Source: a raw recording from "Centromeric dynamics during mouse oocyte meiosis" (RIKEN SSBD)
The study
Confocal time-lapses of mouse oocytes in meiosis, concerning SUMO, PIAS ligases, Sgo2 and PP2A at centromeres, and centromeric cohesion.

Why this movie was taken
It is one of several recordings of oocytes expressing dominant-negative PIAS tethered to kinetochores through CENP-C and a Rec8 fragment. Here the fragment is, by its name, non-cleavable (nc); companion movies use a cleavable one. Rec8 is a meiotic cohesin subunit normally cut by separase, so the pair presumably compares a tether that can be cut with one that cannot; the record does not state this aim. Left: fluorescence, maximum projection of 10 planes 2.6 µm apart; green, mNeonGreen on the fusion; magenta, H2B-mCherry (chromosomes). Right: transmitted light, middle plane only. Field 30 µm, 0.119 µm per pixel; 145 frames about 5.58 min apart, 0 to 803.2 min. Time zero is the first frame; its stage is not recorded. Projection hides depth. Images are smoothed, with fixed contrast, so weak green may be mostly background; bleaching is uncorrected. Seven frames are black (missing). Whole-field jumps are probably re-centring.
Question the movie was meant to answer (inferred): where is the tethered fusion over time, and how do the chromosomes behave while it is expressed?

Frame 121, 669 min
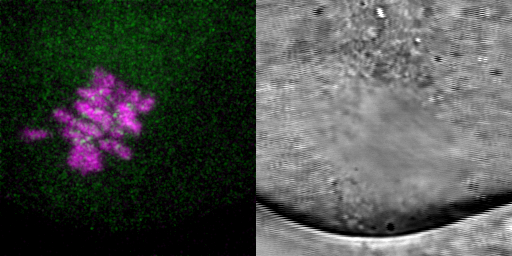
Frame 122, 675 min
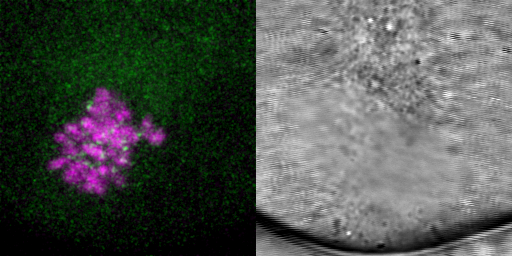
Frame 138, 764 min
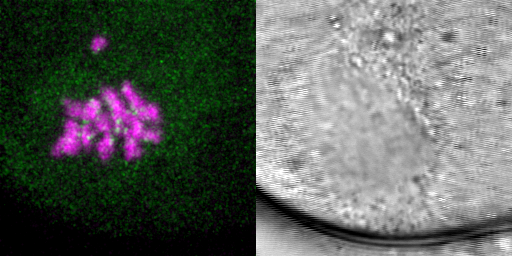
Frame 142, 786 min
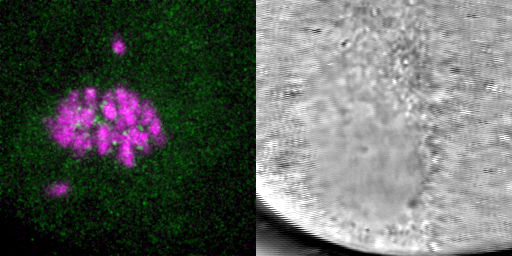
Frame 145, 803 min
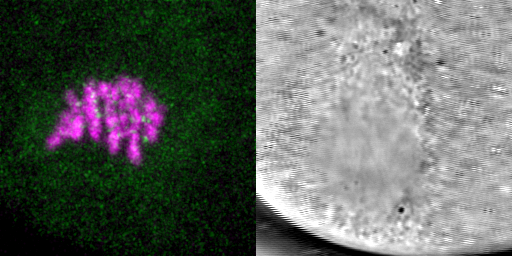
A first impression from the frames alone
Small chromosome bodies repeatedly leave and rejoin the meiosis II plate. Seen: a rod leaves from 653 min and is back by about 675 min. Two small bodies lie off one flank at 708 and 731 min, one stays out at 753-786 min, and another is off the cortical flank at 753 and 786 min. By 803 min no separate body is visible. Each outlier is much smaller than a meiosis I bivalent and shows at most one focus. Known: sisters should stay paired by protected centromeric Rec8 and hold a metaphase II plate. Inference: some bodies may be single chromatids released early, which a lasting dominant-negative PIAS tether could cause through impaired centromeric protection. Mono-oriented sister pairs with repeated attachment correction would look similar at this resolution.

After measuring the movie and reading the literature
Small chromosome bodies wander off meiosis II plate
In two of three mouse eggs carrying a SUMO-ligase blocker built to stay on centromeres after the first division, small chromosome bodies, about half the DNA signal expected of a sister pair, leave the second-division plate for hours, which suggests but does not prove that some sister chromatids came apart early.

Decisive tests are missing: centromere counts on spreads, H2B volumes from the original stacks, and an uninjected or PIAS-active control. One available test goes against the proposed cause: oocyte L15, with the same non-cleavable tether, shows no detached body in 24 frames at the standard threshold.

The observation itself is real. After anaphase I most chromosomes form a meiosis II plate, but in the main oocyte at least one small body is detached in 22 of 27 frames, about 190 to 340 min later. One leaves and disappears into the plate; two then sit off one flank; later one lies off each flank, up to about 6 µm away; none is separate at the end. Time-matched counts are 10/24 in non-cleavable L6, and 0/26 and 0/25 in cleavable L37 and L46. At the strictest threshold they become 22/27, 17/24, 2/24 (L15), 5/26 and 2/25, so the contrast is one of degree.

What are the bodies? Each carries a median of 2.8% of the set's H2B signal (30 measurements of perhaps 2-4 bodies). A dyad should average 5%, a chromatid 2.5%. Detached bodies in the cleavable oocytes at prometaphase II have medians of 5.2 and 6.2%; the difference survives changes of threshold and gamma. L6 contains both small and large bodies. Single chromatids are therefore the best reading, about 65%. Against it, small dyads overlap this range, and cleavable oocytes occasionally show small bodies too (1.8% in L37; 2.6 and 3.6-3.8% in L46).

Could the processing produce this? Not the bodies, which persist over frames. It could shift their size: planes are 2.6 µm apart, so a body between planes looks dim, and main's bodies are dimmer relative to their plate than the calibrators (0.84 against 1.06-1.15). The brightest half still has a median of 3.0%. Projection crowding acts the other way. The calibrators are also earlier in stage and include some merged bodies.

Cause and mechanism are untested. Two of three non-cleavable and none of two cleavable oocytes is suggestive only; I give the lasting tether about 50%, mostly because of print. The probable source, Ding et al 2018, was not readable, but its title and PMC12436617 say SUMO and PIAS maintain centromeric cohesion after anaphase I. The nearest paper opened, PMC12618256, already films single chromatids scattering on the meiosis II spindle after REC8 loss. What is left is only the repeated excursions over hours under this tether, a minor detail.

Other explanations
1. Intact dyads of the smallest chromosomes (18/19) with unstable or mono-oriented attachment. For: size range overlaps; merged foci expected; a few small bodies also in cleavable oocytes. Against: two near-equal small bodies at once, and persistence for hours only in main and L6. About 0.3.
2. Delayed normal prometaphase II congression. For: cleavable oocytes also throw out bodies early (L46 to frame 98, L37 to about 103), and a few marginally detached ones later at threshold 0.4. Against: those are mostly larger, and rare in the +190 min window. This overlaps rival 1; alone about 0.1.
3. Early sister separation, but unrelated to the tether (culture, light, oocyte quality, chance). For: L15 negative; main is from a separate recording; no suitable control. Given early release, about 0.3.
4. Effect of any lasting Rec8 fragment-CENP-C fusion, not PIAS(dn). Not testable here. Green focus contrast in meiosis II is higher in main and L6 (34, 24) than in L15, L37 and L46 (12-16), which fits dose, but contrast was set per movie, so weak; unusable L41 also gave 24.
5. Projection artefact or polar-body chromatin in main. The bodies persist across frames and re-centring jumps and return to the plate; as explanation of the bodies' existence under 0.05. Projection could, however, bias their size (see processing caveat in the report).

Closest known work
Nearest opened: PMC12618256 (passages read). Same: live H2B imaging of mouse eggs, up to four single chromatids scattering on the meiosis II spindle within 1.5 h of REC8 degradation. Differs: cause (dTAG or TRIM-Away) and stage (MII arrest). Left as new: only the repeated leaving and rejoining over hours under this tether, with chromatid identity unproved.
PMC12436617 (passages read): separase S1121A gives single chromatids between meiosis I and II; cites Ding 2018. Different cause, spreads.
PMC8629431 (passages read): loss of centromeric REC8 gives single chromatids after meiosis I. Different cause.
Ding et al 2018 (no PMC copy found, NOT opened): same biology, probably the same movies.
PMC5454377 (abstract only): premature sister separation in aged MII oocytes.
PMC3149067 (abstract only): chromatid scattering in extended metaphase, not oocytes.

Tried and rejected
Counting plate elements by intensity peaks gave 16-28 in all movies tested because overlap hides pairs; not used. MI bivalents were mostly merged and not used as calibrators. Green focus level between movies is confounded by per-movie contrast. My earlier statement that cleavable oocytes have no detached set body this small was wrong at thresholds of 0.3-0.4 and is withdrawn. PMC9656630 and PMC8013787 had no SUMO passage.

